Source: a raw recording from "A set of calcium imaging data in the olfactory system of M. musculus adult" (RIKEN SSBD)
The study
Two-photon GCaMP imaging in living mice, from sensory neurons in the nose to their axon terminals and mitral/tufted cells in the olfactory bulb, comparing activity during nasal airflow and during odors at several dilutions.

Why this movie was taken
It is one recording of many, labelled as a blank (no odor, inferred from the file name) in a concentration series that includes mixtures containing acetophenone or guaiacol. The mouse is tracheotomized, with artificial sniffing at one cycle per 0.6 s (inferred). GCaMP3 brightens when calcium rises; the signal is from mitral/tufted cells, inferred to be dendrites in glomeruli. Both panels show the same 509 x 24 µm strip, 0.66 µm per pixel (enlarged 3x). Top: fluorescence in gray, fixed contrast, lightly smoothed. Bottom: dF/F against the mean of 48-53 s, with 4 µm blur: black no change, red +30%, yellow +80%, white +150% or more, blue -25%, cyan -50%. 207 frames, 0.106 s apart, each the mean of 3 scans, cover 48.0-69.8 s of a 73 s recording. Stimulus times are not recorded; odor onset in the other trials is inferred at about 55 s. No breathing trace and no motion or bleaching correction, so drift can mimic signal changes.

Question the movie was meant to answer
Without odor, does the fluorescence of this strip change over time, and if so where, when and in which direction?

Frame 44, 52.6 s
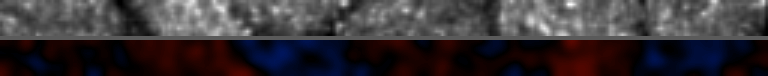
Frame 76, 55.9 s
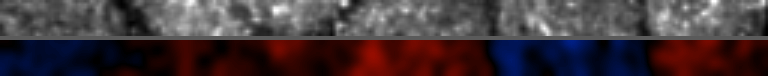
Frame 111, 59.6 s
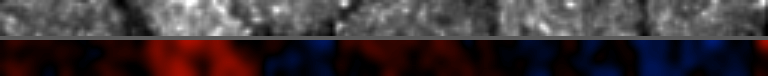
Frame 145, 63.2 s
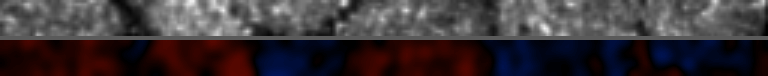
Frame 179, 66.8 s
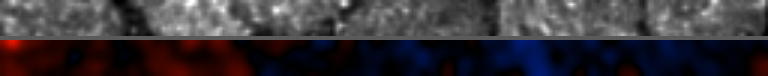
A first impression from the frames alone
One glomerulus is transient at both onset and offset while its near neighbour is sustained. Seen: the middle stretch peaks early, fades over about 3 s, dips to about -6% near 61.3 s, then rises to about 20% at 62.1 s. The glomerulus past the first gap stays raised until about 61-62 s and shows no second rise. The second rise of one overlaps the collapse of the other. Inference: the middle stretch may report change (flow transient, adapting sensory neurons, or rebound from inhibition), while the other reports a steady stimulus. An offset excitation is hard to explain by residual odor that simply stops, so it favours a pressure transient or release from inhibition.

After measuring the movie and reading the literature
A no-odor trial excites one glomerulus twice
In one mouse trial labelled as having no odor, one of six regions in the smell center brightened briefly when an odor pulse would have begun and again when it would have ended, while another stayed raised and faded in between; the cause, traces of odor or a change of air stream, is untested.

What cannot be settled comes first. There is one blank, no stimulus, flow or odor record, and the likely source paper could not be opened. The cause is therefore untested.

What is seen is clear. One of six regions, the middle glomerulus, brightens twice. Averaged over each sniff it reaches +49% in the second sniff after 55.4 s, returns to baseline in about eight sniffs, then reaches +30% in the second sniff after 61.5 s and is nearly gone two sniffs later. All 21 blocks within it show the second rise above every comparison window; none of 78 blocks elsewhere does. The tissue does not move, and averaging three scans per frame cannot produce this. The glomerulus past the first gap rises to +31%, decays to about +10% and ends near 62 s with no second rise, so it is sustained only by contrast. The claimed dip before the second rise is within normal spread.

The odor movies give the clock. Odor responses start at 55.3-55.4 s in four of four, and two regions mark odor offset at 61.44-61.55 s in four of four, though other regions are later or show nothing. The blank's events at 55.51 and 61.55 s fit the same valve sequence. That is inference. The middle glomerulus itself shows no offset rise in any of four odor trials, so the second rise is not its usual behaviour after odor.

Rebound is unlikely: there is no clear dip in the blank, and no rebound follows deep suppression in the odor trials, although long suppression could hide one. Release by the neighbour fails on timing.

That leaves traces of odor and a flow step, which I cannot separate well. For odor, the two glomeruli that respond in the blank are the strongest onset responders in all four odor trials. Against it, a third region that odors always excite is silent in the blank, another changes with the wrong sign, and the map resemblance largely disappears when the middle glomerulus is left out. For flow, airflow responses are known, and two regions show small changes in sniff timing at onset. Against it, the third region keeps its rhythm at the second switch and no other region steps there. I put odor at about 45% and flow at 35%. The reader's argument that residual odor cannot give an offset rise does not hold: a line left idle could release a brief slug when flow returns. That is inference.

Offset responses in cells around glomeruli are known. What remains new is a paired response in one blank, mainly a caution about blanks.

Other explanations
1. Flow or pressure step at switching: about 35%. For: two same-sign events at valve times; airflow-responsive glomeruli are known. At the onset, g5a sniff amplitude reaches 0.149 (baseline 0.125, SD 0.006) and phase moves in g5a (0.33 to 0.45-0.63, SD 0.12), g5b (0.23 to 0.35-0.71, SD 0.12) and g3 (2.50 to 2.53-2.70, SD 0.09), so small changes in sniff drive are not excluded. Against: at the second switch g3 amplitude stays at 0.120-0.136 (baseline 0.129) and its phase at 2.45-2.56; neither g3 nor g5a steps in mean beyond 0.04 at either switch. g5b amplitude falls at the second switch (0.075-0.088 from 0.102, SD 0.010). The later sniff phase of g4 in both events fits either cause.

2. Rebound in g4 after inhibition: about 10%. Against: no dip beyond baseline spread and no rebound in 0 of 4 odor trials despite core suppression of -24% to -49% just before offset. That suppression outlasts the odor, so rebound could be masked.

3. g4 released from inhibition by g2: about 4%. Against: g4 rises at 61.55 s, while g2 is within 0.5 SD of its rhythm and reaches -2 SD only after 62.07 s. Unseen neighbours remain possible.

4. Chance or motion: about 6%. g6 has spontaneous-looking transients at 49.3 and 51.7 s, so such events exist; g4 has none of similar size outside the switches and shift is under 0.1 um. With one trial, coincidence with the switches cannot be tested further.

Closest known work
Nearest: PMC3578271 (passages opened): juxtaglomerular neurons with transient OFF responses whose latency follows odor duration. Same: excitation at offset beside onset cells. Differs: odor given, interneuron cell bodies. Left as new: one region excited at both switch times in a trial labelled blank, in one movie.

PMC6597857 (passages opened): mitral/tufted imaging with artificial inhalation; small transients after odor attributed to incomplete clearance; 9.5% of superficial tufted cells respond to clean air. Differs: no blank pulse.

PMC3610170 (passages opened): apparent offset responses caused by sniff bursts in awake mice. Differs: sniffing here is artificial (inferred).

PMC13116878 (passages opened): cites Iwata 2017; airflow responses in about 50% of glomeruli for sensory axons, 80% for mitral dendrites. Differs: not valve switching in a blank.

PMC4219419 (passages opened): uses mineral-oil trials as null; no offset or rebound result among the searched words.

PMC8691435 (abstract opening only): honey bee glomeruli respond to clean-air pulses. PMC13596557 (abstract opening only): insect antennal-lobe wind responses include sustained, transient, biphasic and offset types. Differ: insects, wind.

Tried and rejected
Rejected as causes of the two rises: motion, saturation, gamma and display scaling, sniff aliasing (cycle-difference and cycle-bin analyses agree). Rejected: the -6% dip and g2 disinhibiting g4 (timing).

Withdrawn from my first draft: that the onset-map correlation identifies odor (it depends on g4), and that sniff drive was unchanged at both switches (small onset changes in g3, g5a and g5b, and a g5b fall at the second switch).

The similarity of the two blank events is real but mostly g4 itself: correlation 0.74 over the strip (0 of 42 null windows as high), 0.72 within g4 (0 of 42, null maximum 0.63), but -0.39 without g4. Small g1 dips (-0.07 and -0.06) near the two switches are only 2-3 SD and not relied on. The blank is displayed about 1.3-1.9 times brighter than Gua 1:300 (field correlation 0.91), so raw brightness was not compared.

